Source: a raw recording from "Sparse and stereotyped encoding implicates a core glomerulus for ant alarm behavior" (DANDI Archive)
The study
The authors image odour-evoked calcium signals in the antennal lobe, the brain's first smell centre, of living clonal raider ants (Ooceraea biroi). They ask how alarm pheromones are represented across its glomeruli and how alike this is between individuals.

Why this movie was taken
It is one of many recordings in which ants received an alarm pheromone, a general odorant or paraffin oil (negative control); it was not chosen for what it shows. A transgenic adult female worker (98-104 days) expresses GCaMP6s in olfactory sensory neurons (ObirOrco-QF2, 15xQUAS-GCaMP6s; brighter when calcium rises). The right antennal lobe is shown, up lateral, right anterior. 4-methyl-3-heptanone (0.75%) is given from 2.3 to 7.3 s. There are 40 two-photon volumes, about 1.2 s apart, from 0 to 47.18 s; 0.385 µm per pixel. Left: fluorescence, dim planes brightened. Right: rise over the first two volumes, black 0% or less to white +150%; falls are not shown. Both are maximum projections of 8 of 33 planes (35-140 µm deep), so depth is lost. Sideways shifts were corrected; remaining movement or depth drift can cause speckle, patches or bright edges on the right. Bleaching was not corrected.

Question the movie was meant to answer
Does fluorescence in the antennal lobe change around the odour pulse, and if so where, when and for how long?

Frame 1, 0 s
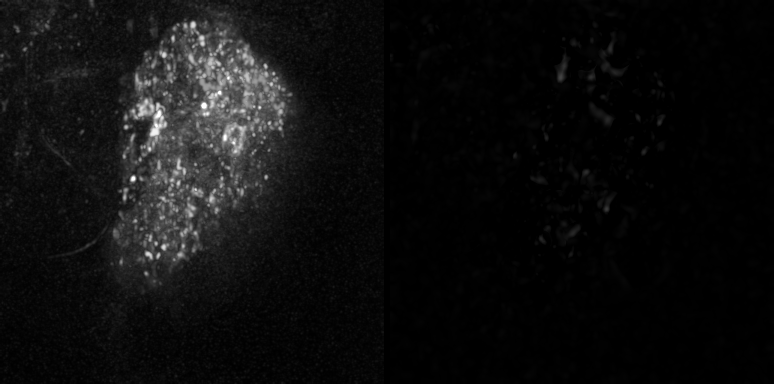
The antennal lobe is at rest, about two seconds before the alarm pheromone arrives. The GCaMP6s here sits in olfactory sensory neurons, whose cell bodies lie in the antenna and whose axons end in this lobe. In insects generally, neurons expressing the same odorant receptor converge on one glomerulus, where they excite projection neurons and local interneurons. Odorant binding opens receptor-Orco channels, the neuron spikes, and calcium enters its terminals through voltage-gated channels, which is what the reporter detects. Clonal raider ants have roughly 500 glomeruli [PMC11265976], so the experiment asks whether 4-methyl-3-heptanone recruits few or many of them.

Resting GCaMP6s already outlines the sensory neuropil, dense with bright puncta that are probably axon varicosities or small bundles, with a distinct ring of puncta in the anterior lobe and a brighter cluster at the posterior margin. That brightness mixes reporter amount, axon density and resting calcium, so it does not by itself mark active glomeruli. The rise map holds only faint, scattered patches, with no glomerulus standing out. However, this volume supplies half of the baseline it is compared with, so the map must look nearly empty. It shows neither that the terminals are silent nor how much change noise and movement produce.

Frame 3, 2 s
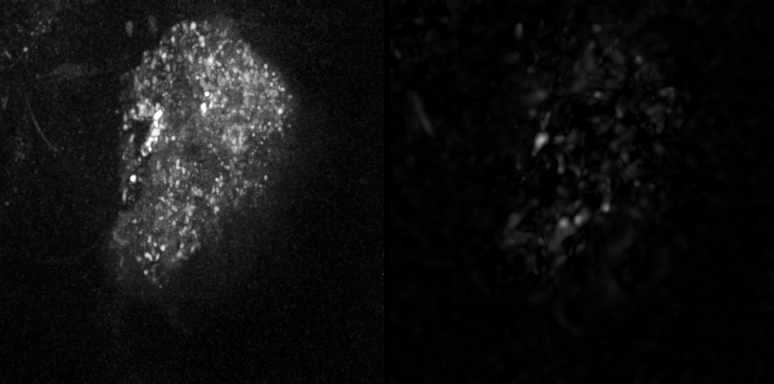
The sensory terminals cannot yet be credited with a response, because the lobe is already moving when the odour pulse starts. The rise map fills in at about 2.4 s mainly because this is the first volume outside the baseline: the lobe changes no more from 1 to 2 s than it did from 0 to 1 s. This volume also starts only 0.1 s after nominal onset, leaving little time for odour to reach the antenna, open receptor-Orco channels and raise calcium in the axon terminals, although scanning it takes about another second.

A compact spot in the bright posterior cluster rises by roughly 75%, with a short row in the medial lobe and weak patches across the neuropil. The first two could be the earliest sensory terminals to respond. However, a fine fibre outside the lobe changes position, a second fibre beside the medial lobe fades from view, and the ring of bright puncta in the anterior lobe dims by about a tenth and blurs. Tissue movement, partly in depth, therefore explains at least some of this pattern. Its cause is unknown; in this group's preparation the antennae are restrained and the odour replaces part of a constant air stream [PMC11265976], so a new puff of air is an unlikely trigger. True activation should persist in the same glomeruli during the pulse.

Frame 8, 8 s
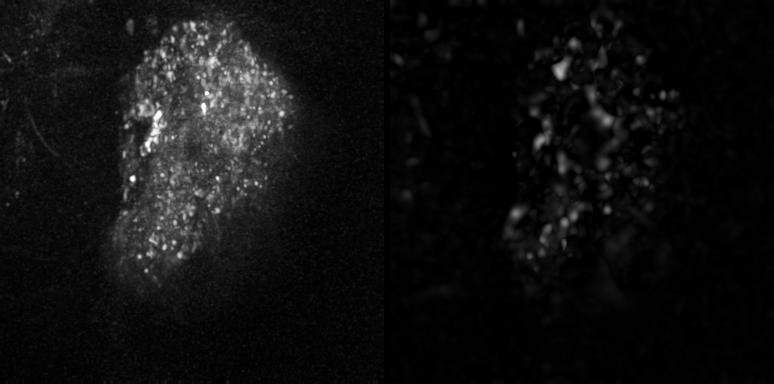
The sensory axons give no clear odour-locked calcium response during the pulse, although one late candidate appears. Odour-driven terminals would be expected to brighten together as a glomerulus, hold or build while receptors are stimulated, and then fade. Instead, most patches change from one volume to the next: the medial row strengthens at 4 s, weakens at 5 s and re-forms with a different shape.

The posterior spot holds from 2 to 6 s, which looks like a sustained response, then halves at 7 s. The displaced fibre outside the lobe follows the same course and slips back to its starting position at 7 s, as the anterior ring sharpens, so the spot more probably reports tissue displacement. My persistence test was too lenient. Bright structures beyond the lobe that appear at 5 and 7 s but not at 6 or 8 s also suggest depth movement.

A compact patch just medial and anterior to the posterior spot appears at 6 s, nearly four seconds into the pulse, with a rise of roughly 50%, and stays at lower strength to 8 s. Its timing fits a slow response, but movement could also produce it. At 8 s, about a second after the pulse, new patches appear laterally and centrally; one volume cannot separate a late response from movement. Weak responses, or responding glomeruli outside the displayed planes, remain possible.

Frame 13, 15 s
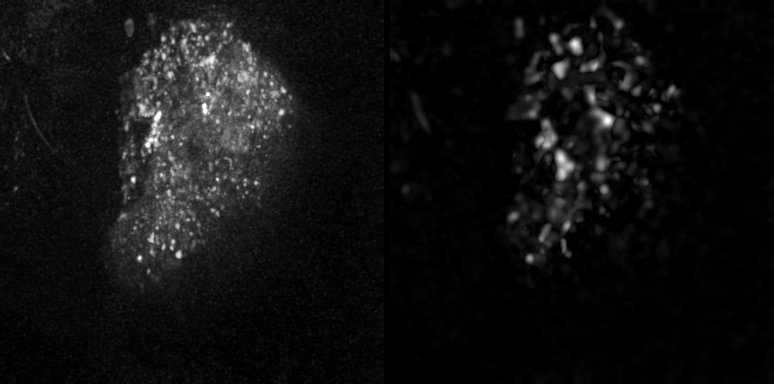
The sensory terminals still show no convincing response to the alarm pheromone, even though the rise map is at its strongest yet at 15 s, almost eight seconds after the odour ended. The lateral and central patches first seen at 8 s persist, so they are not simply noise. They dim at 10 and 11 s, strengthen at 12 s, weaken at 13 s and strengthen again. The compact patch that appeared during the pulse, medial to the posterior spot, is gone by 10 s but returns about twice as strong at 12 and 15 s with no odour present. Its first appearance therefore cannot be read as a response.

Delayed or rebound firing, or network activity feeding back onto the terminals, could recur in fixed places, but the lobe shifting between a few depths fits better. At 10 s an oval structure outside the lobe almost vanishes while another structure appears at the edge of the field; the oval is back by 11 s and strengthens to 15 s. The outlying fibre stays displaced, and one posterior patch has a straight edge unlike a glomerulus. The ant's muscles, gut or haemolymph pumping probably move the brain. A small calcium signal could be hidden beneath this, and recurrence alone cannot identify activated glomeruli.

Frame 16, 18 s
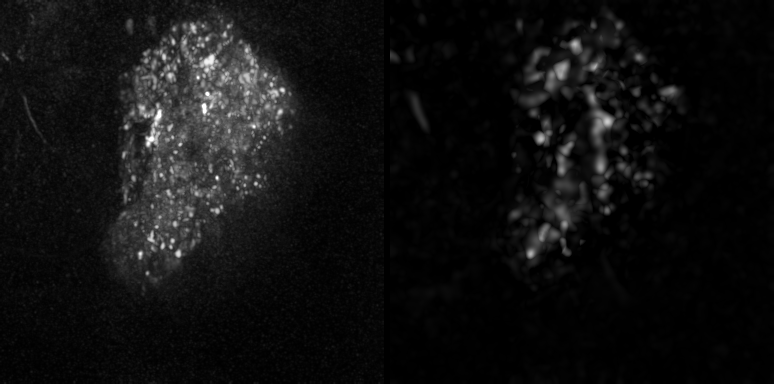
The sensory terminals still give no recognisable odour response. About 11 s after the pheromone ended, the pattern is being rearranged rather than decaying. Lateral and central patches weaken through 17 s, while two compact patches in the posterior lobe remain strong. By 18 s, one volume later, those two shrink and break up as a central strip, the posterolateral patches and the medial lobe brighten.

Reciprocal activity is conceivable, since in other insects local interneurons inhibit sensory terminals presynaptically, so one glomerulus could quieten as others fire. However, the fibre outside the lobe dims with the central patches by 17 s and brightens with them at 18 s, which lobe circuitry would not explain. The brain more probably shifted partway back toward its baseline position, then moved away again, perhaps driven by muscle or haemolymph pumping. The long central strip also looks unlike a compact glomerulus. The persistence of the posterior pair leaves a small local calcium signal possible, but not demonstrated.

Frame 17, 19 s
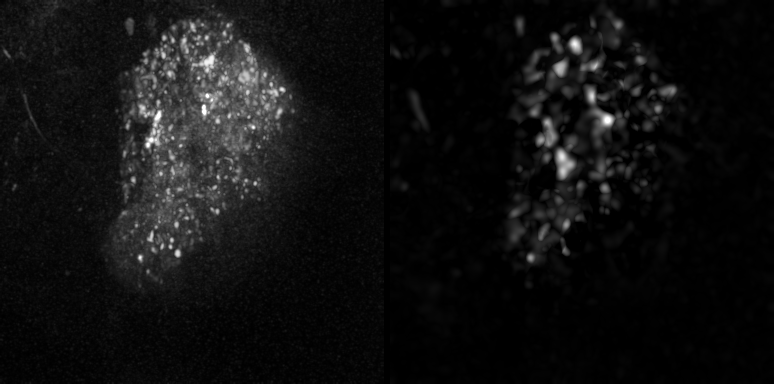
The posterior lobe regains its two compact patches about 12 s after the pheromone ended, but this looks more like the lobe returning to an earlier depth than sensory terminals firing again. The pair had broken up at 18 s. It now re-forms, the more medial patch as a strong three-lobed shape, while the central strip loses most of its medial length and keeps a bright spot near its lateral end.

The whole pattern of rises across the lobe closely repeats the one at 15 s, including a compact lateral patch, and the oval structure outside the lobe, visible throughout, brightens again towards its 15 s level. Odour-driven calcium would not restore structures outside the labelled neuropil, whereas back-and-forth movement would. The outlying fibre remains displaced, so the tissue has not returned to baseline.

The posterior pair's compact shape and recurrence still allow a local calcium signal, perhaps spontaneous firing. Speed alone does not decide, because the three-lobed patch lost about 40% in one volume and GCaMP6s half-decays of about 0.4-1.8 s are reported in mouse cortex [PMC4177405]. The lobe-wide repeat of the earlier pattern is what favours movement.

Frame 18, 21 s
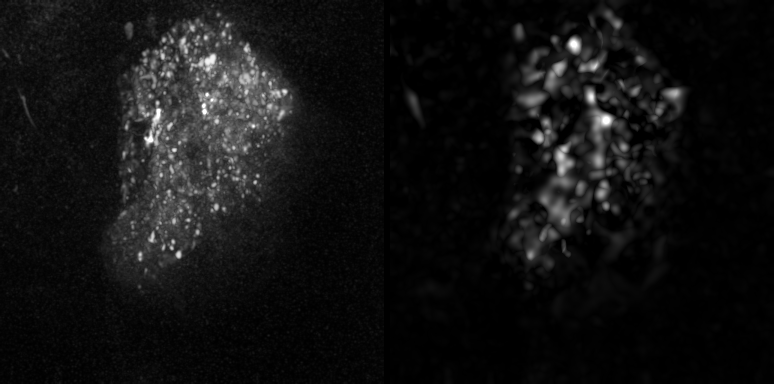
The lobe now lies farther from its starting position than at any earlier time, about 13 s after the pheromone ended, and its apparent rise is the strongest and widest so far. Tissue movement explains this better than newly firing sensory terminals. The central strip lengthens medially, a diffuse area brightens across the medial lobe, and the more lateral of the posterior pair breaks into small spots, as at 18 s. The three-lobed patch dims only slightly.

A new patch follows the lobe's anterior corner and curves along its margin, as expected if the border has shifted beyond its baseline position. In the fluorescence, the bright posterior cluster changes from separate beads to a tailed streak. Faint sheet-like structures appear beyond the anteromedial margin, and the outlying fibre shows its largest apparent rise, so tissue outside the lobe is displaced with it.

The spot at the lateral end of the central strip stays strong in both volumes. It could be locally raised calcium or a displaced bright axon bundle. The diffuse medial rise might include spontaneous activity, but its timing gives no link to the odour.

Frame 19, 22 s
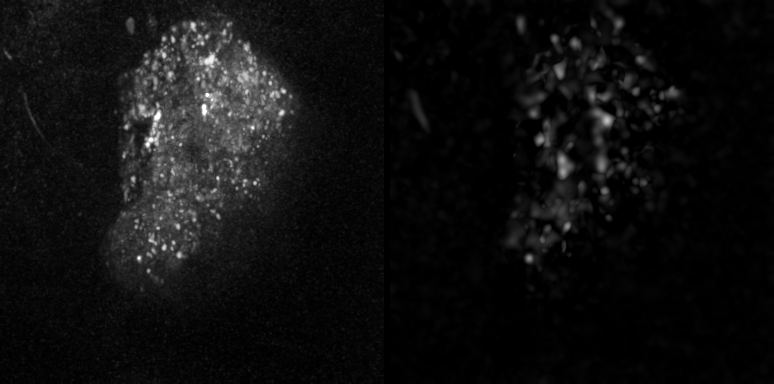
The lobe now loses much of its apparent rise at once, about 15 s after the pheromone ended, as expected if the tissue moves partway back toward its baseline position. The lateral spot, central strip, diffuse medial area and anterior-corner patch all weaken within one volume, and the lobe as a whole loses about half of its rise. The corner patch shrinks from a curved band to a small spot, so the lobe's border probably sits closer to where it began.

Falling calcium across many sensory terminals could also dim the lobe, and GCaMP6s could lose much of its signal in this time. However, the patches change shape as well as fade, the faint sheets beyond the anteromedial margin disappear, and the outlying fibre's apparent rise drops too, which calcium clearance in the terminals would not explain.

The spot at the lateral end of the central strip dims with its surroundings, weakening the case for local activity there. It and a posterior patch remain visible, as does the displaced outlying fibre, so the return is incomplete.

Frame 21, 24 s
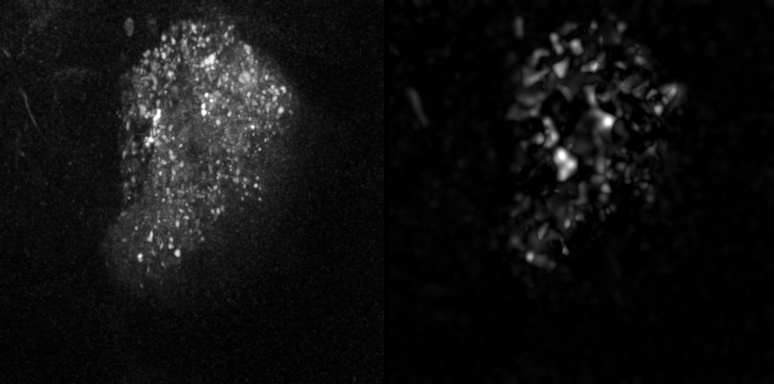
The lobe brightens again in a few fixed places about 17 s after the pheromone ended, too late and too patchy for a simple odour response in the sensory terminals. Over two successive volumes the three-lobed posterior patch rebuilds the shape it had at 19 s, and the spot at the lateral end of the central strip strengthens. The strip's medial part and the diffuse medial area fade or break into small spots.

A compact patch rising steadily over about 2.4 s could be spontaneous firing in one glomerulus. However, the anterior-corner patch regrows, faint curved structures outside the lobe appear only at 23 s, and the outlying fibre stays displaced, so movement probably continues.

The posterior patch and lateral spot strengthen together, over the same two volumes in which the lobe as a whole moves farther from its starting position again. Two separate glomeruli firing in step is possible, but a shared displacement explains the match more simply.

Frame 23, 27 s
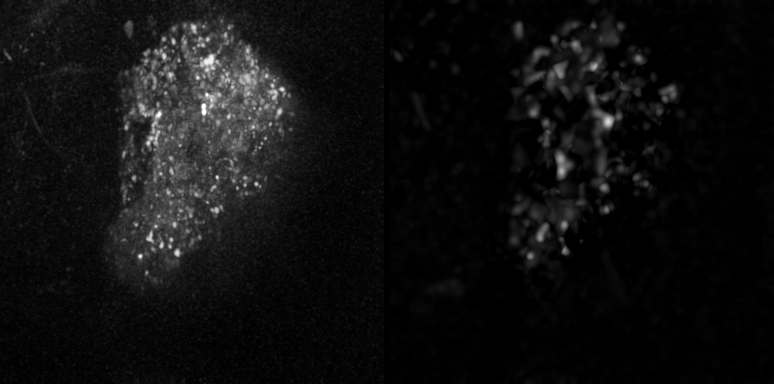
The lobe loses apparent rise unevenly about 19 s after the pheromone ended, which again suggests deforming tissue more than sensory terminals clearing odour-driven calcium. The three-lobed posterior patch narrows and dims first, while the spot at the lateral end of the central strip stays strong at 25 s and weakens only by 27 s. Different clearance times in two glomeruli could produce that order, and a modest local calcium signal at the lateral spot remains possible.

However, a patch near the lateral margin doubles in apparent rise at 25 s and loses more than half of it one volume later. GCaMP6s can decay that fast, but this patch had also come and gone at 15, 19 and 21 s, whenever the lobe lay in a similar arrangement. Outside the lobe, a faint curved structure appears only at 25 s, and the outlying fibre dims by 27 s along with the lobe. Meanwhile the medial lobe gains more distinct puncta in the fluorescence, as if another depth has come into view there. The brain is probably moving partway back toward baseline, with its medial part displaced differently from the rest.

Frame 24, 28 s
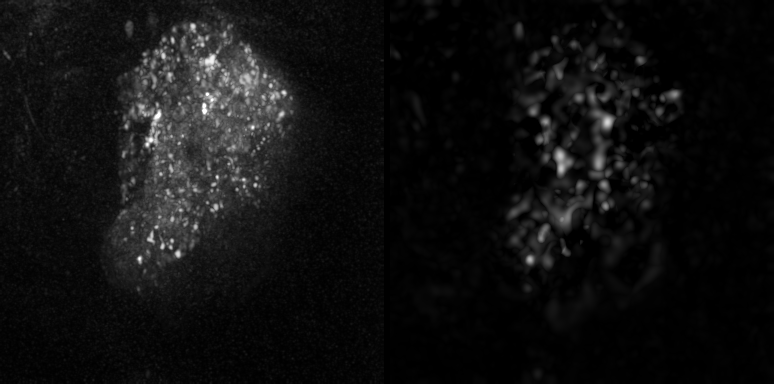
The lobe rearranges again about 20 s after the pheromone ended, too late and too irregular for sensory terminals answering the pulse. The three-lobed posterior patch recovers some brightness after dimming at 27 s, and the central strip strengthens toward its medial end, while its lateral spot holds and several lateral patches weaken. In the medial lobe, the diffuse rise becomes a branching, V-shaped band, which resembles displaced boundaries between glomeruli more than one filled glomerulus.

Faint curved structures also appear beyond the anteromedial margin, outside the labelled neuropil, where sensory-terminal calcium should not reach. This supports the medial tissue still deforming or changing depth. The outlying fibre, however, stays faint while the posterior patch and strip brighten, so it gauges movement of its own plane rather than of the whole lobe. The posterior patch and lateral spot keep their shape and place, so spontaneous local firing remains possible, without any visible link to the odour.

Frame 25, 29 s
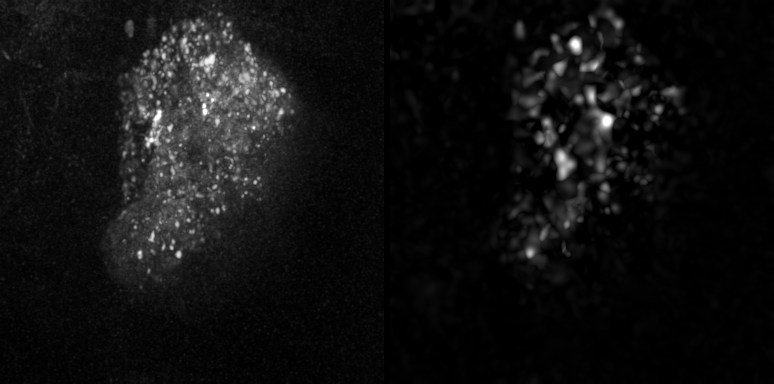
The lateral lobe gains apparent signal while the medial lobe loses it, about 22 s after the pheromone ended, so the tissue is probably tilting or deforming rather than sensory terminals answering the pulse. Laterally, the compact patch last seen at 25 s returns within one volume and a curved patch grows at the margin, where the labelled neuropil also seems to reach slightly further out. Medially, the V-shaped band breaks into weak fragments after a single volume, which supports displaced tissue over a filled glomerulus. The curved structures beyond the anteromedial margin vanish with it, and the outlying fibre nearly disappears from both the fluorescence and the rise map.

The spot at the lateral end of the central strip reaches its strongest level so far as the strip's medial part dims, and the three-lobed posterior patch keeps its shape. Spontaneous calcium in a few terminals could add to both. The lateral patch has now appeared and gone several times at one site, always together with rises elsewhere in the lobe, so it is more probably a structure moving in and out of place than a glomerulus firing.

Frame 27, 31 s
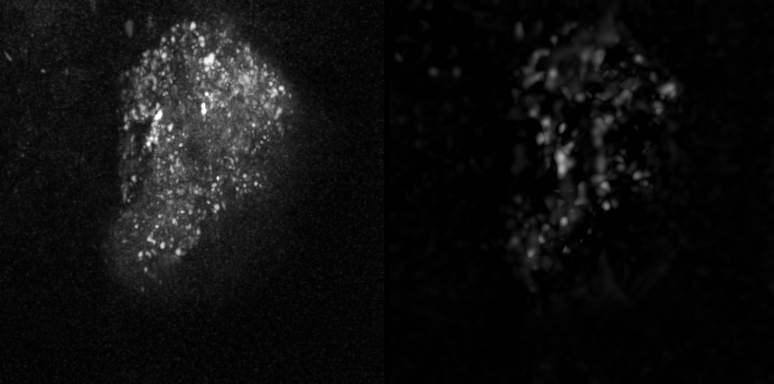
The lobe holds its arrangement for one volume, then abruptly loses its strongest apparent rises about 24 s after the pheromone ended, which tissue movement explains better than sensory terminals clearing calcium. At 30 s the lateral patch and the spot at the lateral end of the central strip stay just as bright, and the fluorescence changes little, so the brain is briefly still. By 31 s the lateral patch has lost about nine-tenths of its rise and the lateral spot falls to less than a third. The patch's loss is faster than most GCaMP6s decays reported in mouse cortex, where half-decays are about 0.4-1.8 s [PMC4177405]; the spot's would be possible for calcium alone.

The three-lobed posterior patch only narrows and dims, while the anterior-corner patch broadens slightly, so the loss is not uniform clearance. The lobe also comes closer to its starting position in the same volume. Small spots outside the posterolateral lobe appear at 30 s, and faint sheet-like structures emerge beyond the lateral and anteromedial margins at 31 s. The brain therefore probably shifted again, partly in depth, and two volumes of persistence are too few to count as activity.

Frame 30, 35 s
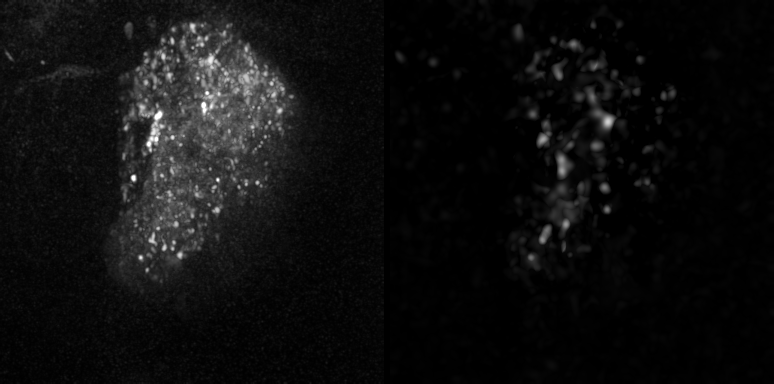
The spot at the lateral end of the central strip returns abruptly at 33 s, then dims but persists to 35 s, almost 28 s after the pheromone ended. Spontaneous firing could raise calcium in these sensory terminals within one volume, and the spot does stand out in the fluorescence, nearly doubling at 33 s while the tissue around it stays level. However, it had been nearly absent for only one volume, and over the recording so far it strengthens when the lobe lies far from its starting position and weakens when it comes back. A bright structure moving in and out of the displayed planes fits that better.

By 35 s the apparent rise has dropped to its lowest since about 11 s: the anterior-corner patch fades, the central strip breaks into spots and the three-lobed posterior patch loses its upper lobe. A long fibre beyond the posterior lobe, seen in the first seconds and then faint, is clear again, so the tissue has moved back toward its starting depth. A diffuse medial patch is strongest at 33 s and fades slowly, leaving slow local calcium possible there, but nothing links it to the odour.

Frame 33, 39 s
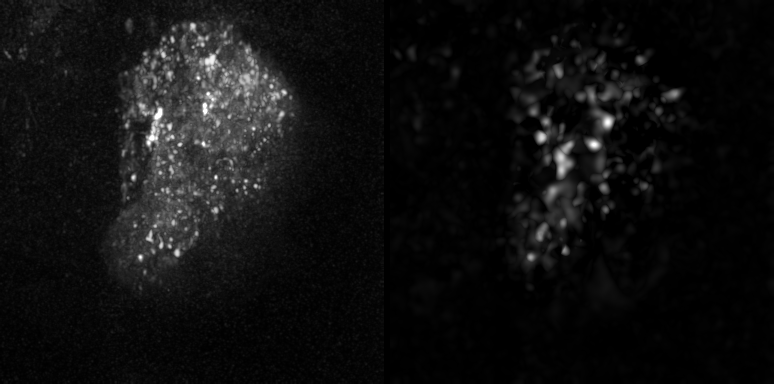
Between about 29 and 32 s after the pheromone ended, one compact spot just medial to the lateral spot brightens abruptly, the movie's best candidate so far for local calcium in a few sensory terminals. It is weak at 35 s, more than doubles its rise at 36 s to about 115%, peaks at 38 s and stays strong through 39 s. The spot is about 4 µm wide and stays in place. In the fluorescence it becomes more than twice as bright while its surroundings do not change. It also appears while the lobe lies closest to its starting position in many seconds, when displacement should create least apparent rise. Sensory neurons in pupae of this species fire spontaneous calcium transients [PMC13733831], so spontaneous firing in an adult is plausible, though a small structure drifting into view cannot be ruled out.

The wider lobe is less stable. The three-lobed posterior patch dims to a thin remnant at 38 s, then regains its shape one volume later, as the lateral spot recovers and patches brighten across the lobe. The long posterior fibre fades by 38 s, while a faint V-shaped structure emerges beyond the anteromedial margin, so the depth has probably shifted again. The diffuse medial patch strengthens slowly. Neither it nor the spot is linked to the odour.

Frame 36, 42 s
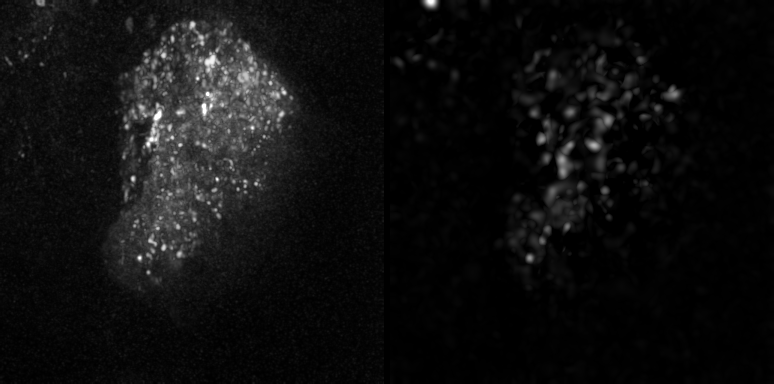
The compact spot now fades smoothly about 33 to 35 s after the pheromone ended, as calcium in a few sensory terminals would if their firing were declining, while the rest of the lobe loses apparent rise with no new sign of an odour response. The spot is as strong at 40 s as at 39 s, then loses about a quarter at 41 s and a little more at 42 s, without moving or changing size. It has lasted about 6 s, and its surroundings stay level in the fluorescence, so bleaching or lobe-wide displacement explains it poorly. The lateral spot behaves differently: it dims in two steps to about half by 42 s, and the three-lobed posterior patch fades while keeping its outline, as the lobe returns toward its starting position.

Tissue outside the lobe is still moving: the faint structure beyond the anteromedial margin changes shape at 40 s and vanishes by 41 s. At 42 s, puncta beyond the posterolateral margin sharpen, and a structure at the edge of the field gives the strongest rise anywhere, probably by moving into view. The diffuse medial patch becomes rounder and speckled. That shape is more like a glomerulus, but one volume cannot separate slow calcium from a new depth.

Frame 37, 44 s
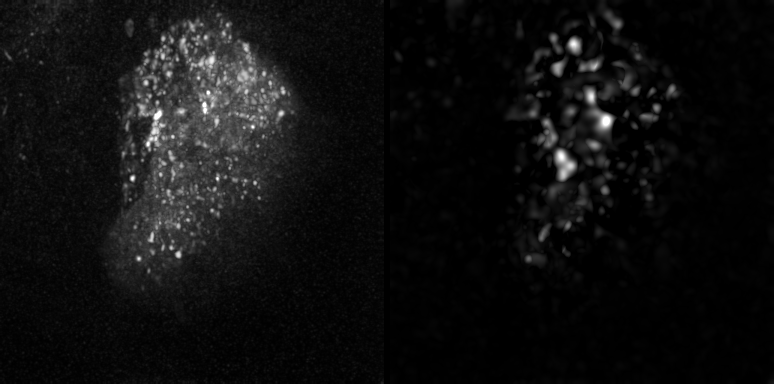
The lobe abruptly rearranges about 36 s after the pheromone ended, too late and too irregular for sensory terminals answering the pulse. Within one volume, the lateral spot rebounds to the strongest rise in the lobe, the three-lobed posterior patch regains its full outline, and compact patches reappear in the lateral lobe. Spontaneous firing could raise calcium this quickly in several glomeruli. However, the edge-of-field structure vanishes at the same moment, the puncta beyond the posterolateral margin fade, and the pattern of rises closely resembles those at 15, 19 and 30 s. The tissue has probably returned close to an earlier depth.

The diffuse medial patch breaks into faint fragments, which weakens the case for a filled glomerulus with slowly changing calcium. The compact spot medial to the lateral spot ignores all this: it keeps its place and continues its slow decline while its neighbours double or brighten further. That independence makes it the better candidate for local calcium. The renewed rises also show that the dimming by 42 s was not mainly bleaching.

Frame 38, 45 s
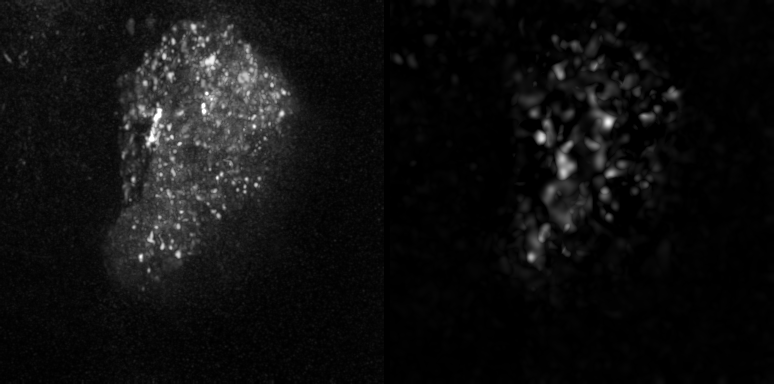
The lobe rearranges again about 37 s after the pheromone ended, much more as tissue changing depth than as sensory terminals responding. The brightest lateral patch vanishes within one volume, while a compact spot appears at the posterior margin. In the fluorescence, the posterior cluster beside it changes from beads to a streak, as it did at 21 s, and puncta well outside the lobe sharpen.

The diffuse medial patch re-forms as a rounded area with a brighter rim. In honeybees, sensory axons end mainly in the outer layer of each glomerulus, so this could be a glomerulus, making my 44 s doubt about its identity too strong. However, it broke up and returned within about 2.4 s, and the medial lobe's border is now clearer, so it has probably come into view rather than become active.

The lateral spot and three-lobed posterior patch dim but keep their places. The compact spot between them continues its gradual fade, now to less than half of its peak, whichever way the lobe shifts. A slowly ending burst of calcium in a few terminals fits this best, still with no link to the odour.

